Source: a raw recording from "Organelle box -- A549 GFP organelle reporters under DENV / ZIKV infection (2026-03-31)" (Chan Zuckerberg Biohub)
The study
Live A549 human lung adenocarcinoma cells, each well carrying one GFP-tagged organelle marker, were imaged in 3D on a spinning-disk confocal. Conditions were Zika virus, Dengue virus and two uninfected wells. With this marker there are 9 Zika fields (well D1), 9 Dengue fields (C1) and 18 uninfected fields (A1, B1).

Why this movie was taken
It is one field of the Zika well, part of a systematic collection and not chosen for what it shows. Left panel: GFP-tagged SEC61B, marking endoplasmic reticulum, as a maximum projection that may not span the full cell depth; gamma 0.7, fixed contrast, brightest parts may saturate. Right panel: label-free phase of the same field, one plane. Scale 0.352 µm per pixel. Four frames, at 0, 6, 12 and 18 h after the first; filming began a few hours after virus was added (exact delay and dose not given). No channel reports which cells are infected. Cells can move, divide or detach unseen between frames. Bleaching, drift and focus are uncorrected. Fields of one well may overlap and are not independent replicates.

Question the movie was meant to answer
Do the distribution and brightness of the ER marker, and the cells' appearance in phase, change over 18 h in the virus-exposed well, and how does this compare with uninfected wells?

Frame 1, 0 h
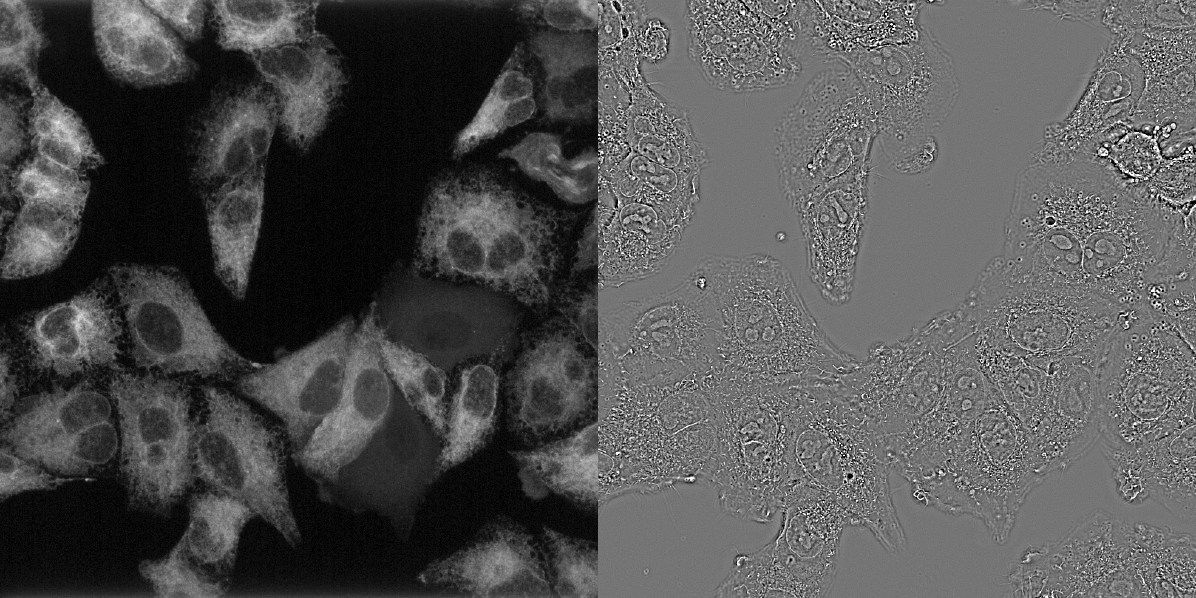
These A549 cells carry GFP on SEC61B, a tail-anchored subunit of the Sec61 translocon, the channel that feeds newly made secretory and membrane proteins into the ER. The marker therefore outlines the ER as one continuous membrane, from nuclear envelope through dense perinuclear ER to thin peripheral tubules. Zika depends on this organelle: in other work, its polyprotein is translated and inserted at the ER, and its non-structural proteins then fold the membrane into replication compartments, often gathered beside the nucleus. The experiment asks whether that takeover becomes visible as redistributed marker or as cell damage.

A few hours after exposure, most cells still have an ordinary ER: SEC61B rims dark nuclei, fills the cytoplasm and frays into a lacy network at spread margins. In phase they are flat and attached in loose islands, with clear nucleoli and granular cytoplasm. Marker level varies; two cells are dim and nearly featureless, probably from low expression. One cell to the left has a bright juxtanuclear concentration, and a few near the right edge are contracted and refractile, with folded, bright ER. These could reflect early infection, but equally cell shape, division or stress, so I treat this as the baseline.

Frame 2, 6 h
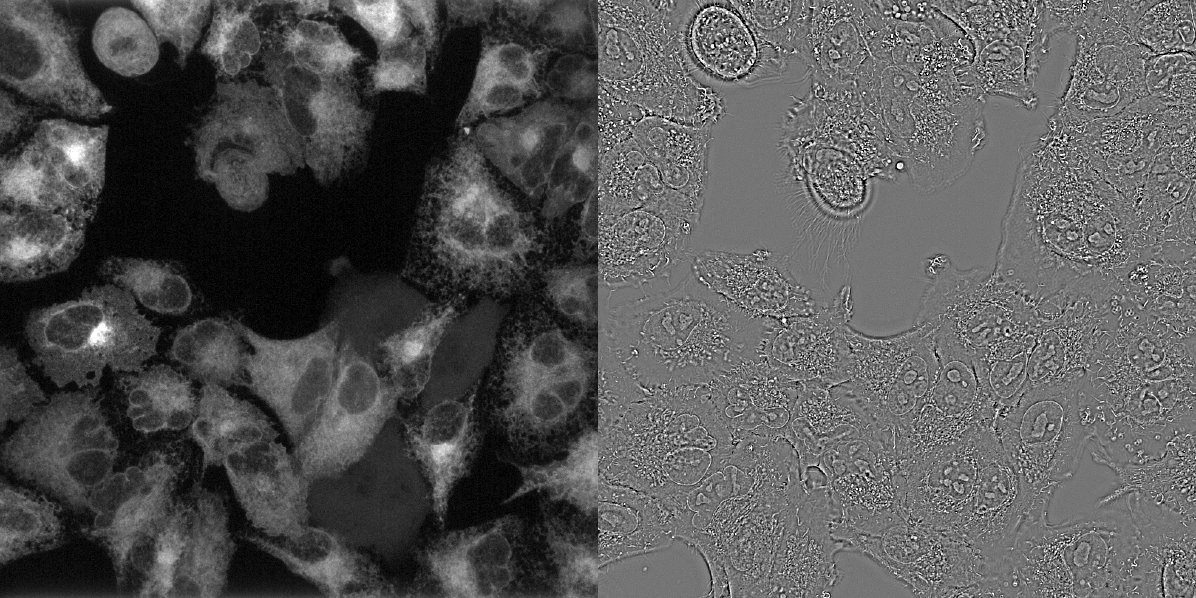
In a subset of cells the ER is now gathering beside the nucleus. The left-hand cell that already had a juxtanuclear concentration now packs SEC61B into an intense patch of about 50 µm², up from about 30, lodged in a nuclear notch that was already present at 0 h. The rest of its ER is dimmer and sheet-like, partly because the cell has spread over more area. Other concentrations have appeared in the upper-left cluster and in several cells to the right. This fits Zika clustering ER membrane into perinuclear replication compartments, as seen live in infected HeLa cells [PMC10754076]. Lobed nuclei are no sign of it, since uninfected A549 cells in this dataset have them too. Those uninfected fields at 6 h show perinuclear brightening but almost no such compact patches.

The population is not collapsing: cells are more crowded, and three dim cells stand where there were two, suggesting division or migration. Two cells have rounded up. One is a smooth oval whose ER is excluded from a central bar, as expected around condensed chromosomes, so mitosis is likely; the other trails retraction fibres without a clear chromosome plate. Similar rounding occurs without virus. Many neighbours keep a lacy, ordinary ER, so the response is uneven.

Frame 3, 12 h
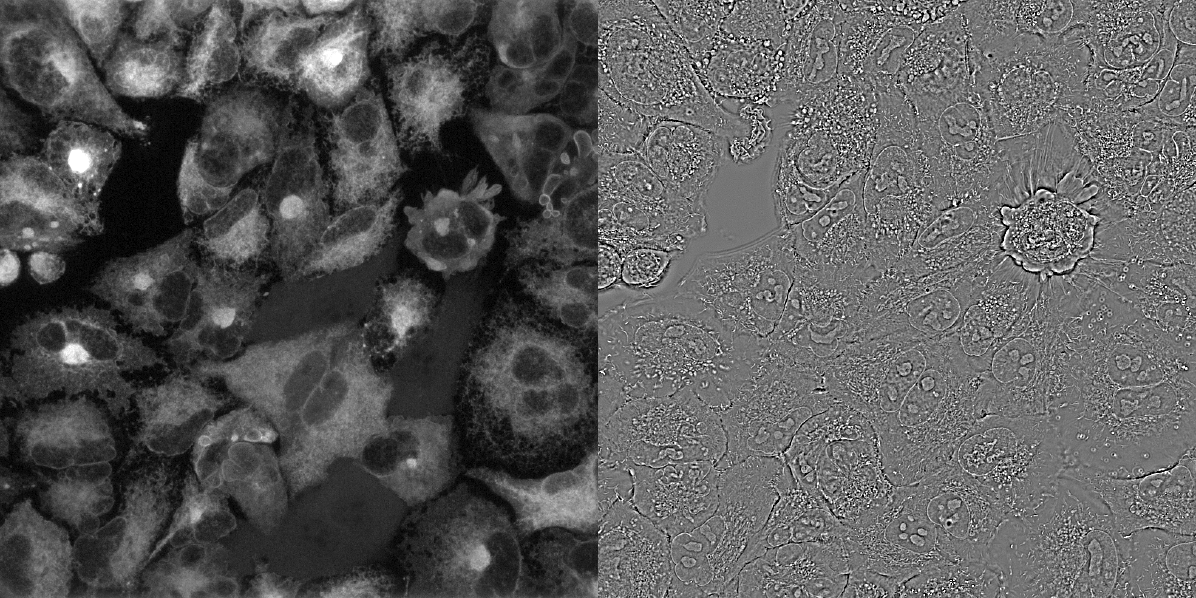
The ER takeover is now sharper and more widespread. In roughly eight or more cells, SEC61B membrane has condensed into compact, well-bounded bodies, several of them about 8 µm across, beside or between nuclear lobes, where at 6 h most concentrations were diffuse. The left-hand cell keeps its juxtanuclear patch, so this is a lasting reorganisation. Three uninfected fields carrying the same marker show no comparable bodies at 12 h, so culture time and marker expression alone do not explain them. Zika is the likely driver: in other infected cells, dense SEC61B-marked ER overlaps double-stranded viral RNA [PMC7708840]. Even so, SEC61B shows membrane, not virus. Peripheral ER remains lacy in many cells, including some with a body. A second form also appears: SEC61B-rimmed swellings with dark interiors at the margin of a right-hand cell and in a lower-central one.

One cell, probably the spread, lobed-nucleus cell of 6 h, has contracted, leaving retraction fibres and blunt protrusions. Its dark nuclear regions are still bounded, with ER bodies between them, arguing against mitosis; injury is possible, but contraction can be reversible. Two small round cells at the left edge may be dying or newly divided. The population still fills the gap, and both cells rounded at 6 h are no longer round there, consistent with division or respreading.

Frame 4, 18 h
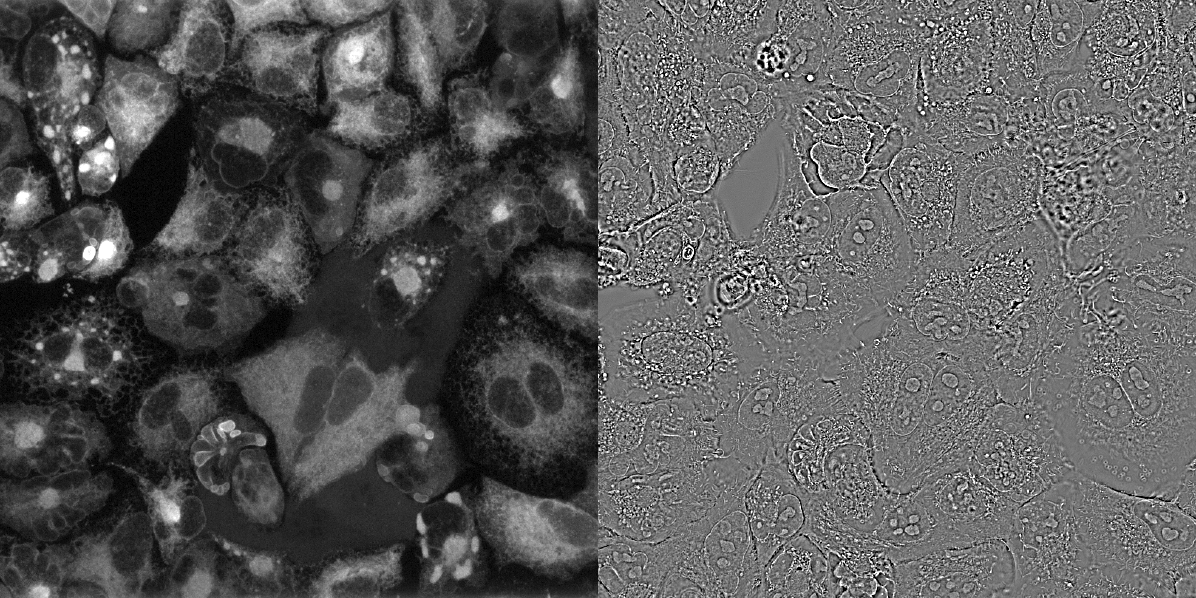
The ER takeover is diversifying, with depletion around some bodies and fragmentation of others. In a cell beside the narrowing gap, probably one whose ER was diffuse at 12 h, SEC61B membrane now fills a mass about 13 by 11 µm against a lobed nucleus, while the rest of the cytoplasm has lost over half its signal; phase shows bold, folded contours there. Here existing membrane has probably been drawn into the mass. The left-hand cell does the opposite: its central patch has shrunk by about half, small satellite globules surround it, and its peripheral ER has thinned to a wide-meshed net. Its membrane seems to disperse rather than keep concentrating, whereas in infected HeLa cells small clusters mostly merged inward [PMC10754076]. Several other left-hand cells also carry globules. A neighbour's round body persists, slightly smaller and dimmer.

Injury looks confined to a few cells. The contracted cell is no longer recognisable; a flat cell with an ER body and lobed nucleus lies nearby, under disordered material in phase, so respreading and death both remain possible. A lower-central cell has SEC61B membrane stretched around dark compartments, perhaps the ER-derived vacuolation reported for Zika [PMC6971992] or a deeply lobed nucleus. Most cells remain attached, many with lacy ER. Compact bodies and globules remain absent from the three uninfected fields, so their spread is probably viral.

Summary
SEC61B marks the ER, where cells make secretory and membrane proteins and where, in other work, Zika builds its replication compartments. At 0 h, most A549 cells carried an ordinary ER, continuous from nuclear envelope to lacy periphery; one had a bright juxtanuclear concentration. By 6 h, several cells were gathering ER beside their nuclei. By 12 h, roughly eight or more had compact bodies, rimmed swellings had appeared in two, and one cell had contracted into a spiky form. By 18 h, one cell had a large ER mass in depleted cytoplasm, the earliest responder's patch had shrunk among satellite globules and wide-meshed ER, and one cell's SEC61B membrane was stretched around dark compartments. The contracted cell's fate is unclear. Meanwhile the population spread, probably divided, and nearly closed its gap. The likely sequence is gathering, condensation, then depletion or fragmentation, at different times in different cells. Three uninfected fields did not show it, so viral remodelling is the best explanation, but infection was not measured cell by cell.

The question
ER distribution clearly changes in this virus-exposed field: mostly reticular at 0 h, concentrated in some cells at 6 h, condensed at 12 h, and globular or depleted in several at 18 h. The same automatic count of compact bright objects rises from 4 to 14, 24 and 43, but stays at 5 or fewer at every time in three uninfected fields from both control wells. A second Zika field and a Dengue field also develop bodies, so the response is not unique to this field or to Zika. Brightness is redistributed rather than clearly gained: mean signal over cell-covered area stays within about 3%, although saturation, partial depth and possible bleaching limit this. Uninfected fields lose roughly 4 to 12%.

Phase is less specific. Lobed nuclei, rounded cells and retraction fibres also occur without virus. The folded contours and disordered material at 18 h were not seen in the three uninfected fields, but are rare here, and most cells stay attached. With one well per virus and three of 18 uninfected fields examined, the comparison is strong for ER bodies and weak for cell loss.

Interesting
1. The dim, featureless cells show no bodies at any time, and the brighter pair of smooth-ER central cells also lacks them through 18 h. They may be uninfected, or low marker expression may hide or prevent bodies in the dim cells; similarly dim cells occur without virus. Their lack of visible bodies is fairly sure; the cause is not. Stain for NS3 or double-stranded RNA, and for an endogenous ER protein.

2. Bodies have different fates. Most are hard to pick out in phase; one round body persists from 12 to 18 h, only slightly smaller, while the left-hand cell's patch roughly halves as satellites appear. In infected HeLa cells, small clusters mostly merged inward [PMC10754076]. Fragmentation, new peripheral sites or membrane turnover could explain the difference; six-hour gaps cannot separate them. Frequent imaging with photobleaching recovery would test membrane continuity, and correlative electron microscopy would separate viral vesicles from stacked ER.

3. The lower-central cell has a bright, uneven ER cap at 12 h and stretched compartments at 18 h, beside a rounded cell body. This could be ER vacuolation, a deeply lobed nucleus or one cell engulfing another. I am unsure. Imaging every few minutes with DNA, plasma-membrane and lumenal ER markers would distinguish them.

